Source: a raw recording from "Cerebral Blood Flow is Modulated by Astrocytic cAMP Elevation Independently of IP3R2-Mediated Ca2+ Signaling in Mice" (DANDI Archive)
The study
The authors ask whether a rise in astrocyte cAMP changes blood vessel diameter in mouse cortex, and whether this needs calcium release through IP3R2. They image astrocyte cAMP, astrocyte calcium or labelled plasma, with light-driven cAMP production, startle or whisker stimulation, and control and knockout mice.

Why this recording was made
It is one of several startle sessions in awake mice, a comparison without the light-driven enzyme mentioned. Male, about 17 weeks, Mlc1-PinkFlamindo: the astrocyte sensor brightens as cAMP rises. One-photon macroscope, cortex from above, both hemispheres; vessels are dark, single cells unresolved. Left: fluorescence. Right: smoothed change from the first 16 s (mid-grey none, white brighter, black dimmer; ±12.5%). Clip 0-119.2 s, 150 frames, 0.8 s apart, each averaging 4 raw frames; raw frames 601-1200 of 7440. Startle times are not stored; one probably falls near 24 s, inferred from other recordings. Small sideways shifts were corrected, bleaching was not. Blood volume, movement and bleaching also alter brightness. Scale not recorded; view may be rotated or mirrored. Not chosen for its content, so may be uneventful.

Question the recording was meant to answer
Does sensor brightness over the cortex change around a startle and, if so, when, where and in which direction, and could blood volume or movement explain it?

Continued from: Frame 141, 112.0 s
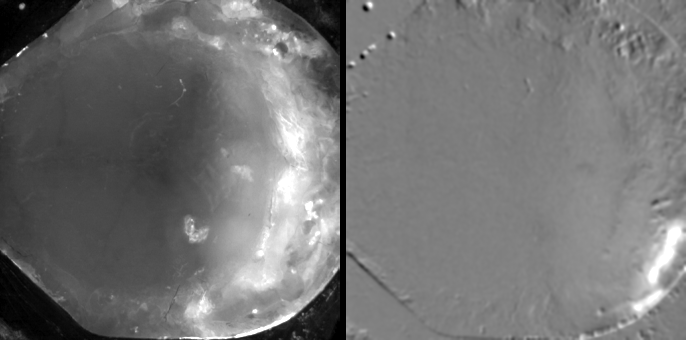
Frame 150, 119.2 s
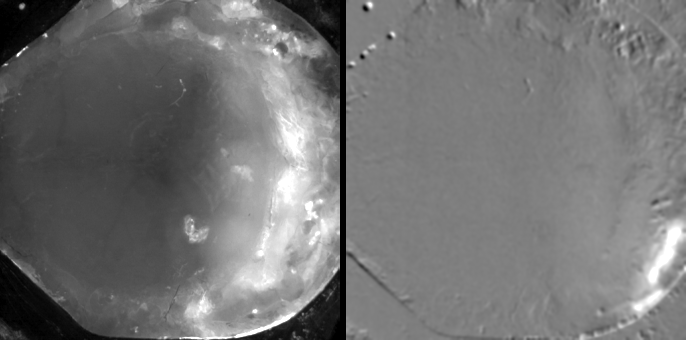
The cortex stays at rest to the end of the clip. Both hemispheres remain within about 0.5% of reference, at or just below it, and neither the presumed sinus Y nor a fast surge returns. Any further dimming there is no larger than the flicker; bleaching remains its simplest explanation. The posterior tissue keeps fading, from about 1% to 0.7%, while the margin and marks beside it are essentially unchanged, so its slow brightening does not behave like a lasting shift.

Across the clip, the cortex brightened quickly around the presumed startle and again near 76 s, most strongly along the presumed sinuses, with a slower venous pattern after each. Movement and blood volume or oxygenation can account for most of this. The posterior tissue alone showed a slow rise, over about 15-20 s, and a decline over the following minute, which could be blood or cAMP. Cortical astrocyte cAMP shows no clear, lasting rise, but without a blood-volume measurement or recorded startle time, a small or brief one cannot be excluded.

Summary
Cortical astrocytes are thought to respond to arousal when locus coeruleus noradrenaline reaches their β-adrenergic receptors, and Gs-driven adenylyl cyclase then makes cAMP. Pink Flamindo reports the pooled result, seen through blood that absorbs light.

The cortex stayed at baseline until 22.4 s. It began to brighten at 23.2 s and by 24.8-25.6 s had risen about 1.5% anteriorly, 3-5% posteriorly, and 5-10% in bands beside the midline. Anterior cortex was back at baseline by 27.2 s. A second surge followed at 30.4-31.2 s, mainly in the bands. A Y of presumed venous sinuses and surface veins then stayed bright until about 40 s and faded by about 46-54 s. A new fast event at 75.2-79.2 s was followed by a small, brief dip and a weaker Y near 84 s, almost gone by 96.8 s. The cortex ended at or just below baseline, where bleaching may contribute.

Fast steps and vessel-shaped patterns suggest movement and venous changes more than astrocyte cAMP. Posterior tissue rose slowly to about 2% and declined to 0.7%.

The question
The movie answers this partly. Brightness does change around the presumed startle: it rises from 23.2 s across both hemispheres, most strongly along the presumed transverse sinuses, and largely reverses by 27.2 s, with at most a 0.3% dip afterward. Movement and blood could explain most of it: displacement marks and blurring accompany each fast surge, the slower Y follows veins, and in other work large draining and meningeal veins lose haemoglobin at locomotion onset (PMC11931294). The cortex shows no clear sustained rise, which agrees with two-photon work where an air-puff startle did not significantly raise astrocyte cAMP (PMC6981284). A small or brief response cannot be excluded. Startle time is unrecorded, but four other mice of this series also jolt at 23-25 s, which supports a shared stimulus then; none shows a matching jolt at 76 s, so that event was probably the animal's own.

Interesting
1. A slow venous pattern followed both fast events, and a Y also appears in the four other mice. It could mean arousal or movement leaves large veins holding less, or more oxygenated, blood for 10 s or longer. I am fairly sure of the pattern, less of its cause. Two-wavelength reflectance imaging with labelled plasma would test it.

2. The presumed transverse sinuses brightened together at first, but at 77.6 s one faded while the other strengthened. Drainage might shift between sides during a twist or strain, though tilt is equally possible. My confidence is low. Head-force and body video with labelled plasma could separate these.

3. Posterior tissue, probably midbrain or cerebellum, brightened smoothly from about 38 s, peaked near 54 s and then declined apart from the second event. The margin stayed level meanwhile, and the four other mice show a similar posterior rise, so a lasting shift or scattered light is unlikely. The pace would suit astrocyte cAMP, which can take 30-40 s to peak (PMC6981284), but slow blood changes are as possible. A cAMP-insensitive sensor and β-receptor blockade would test this.

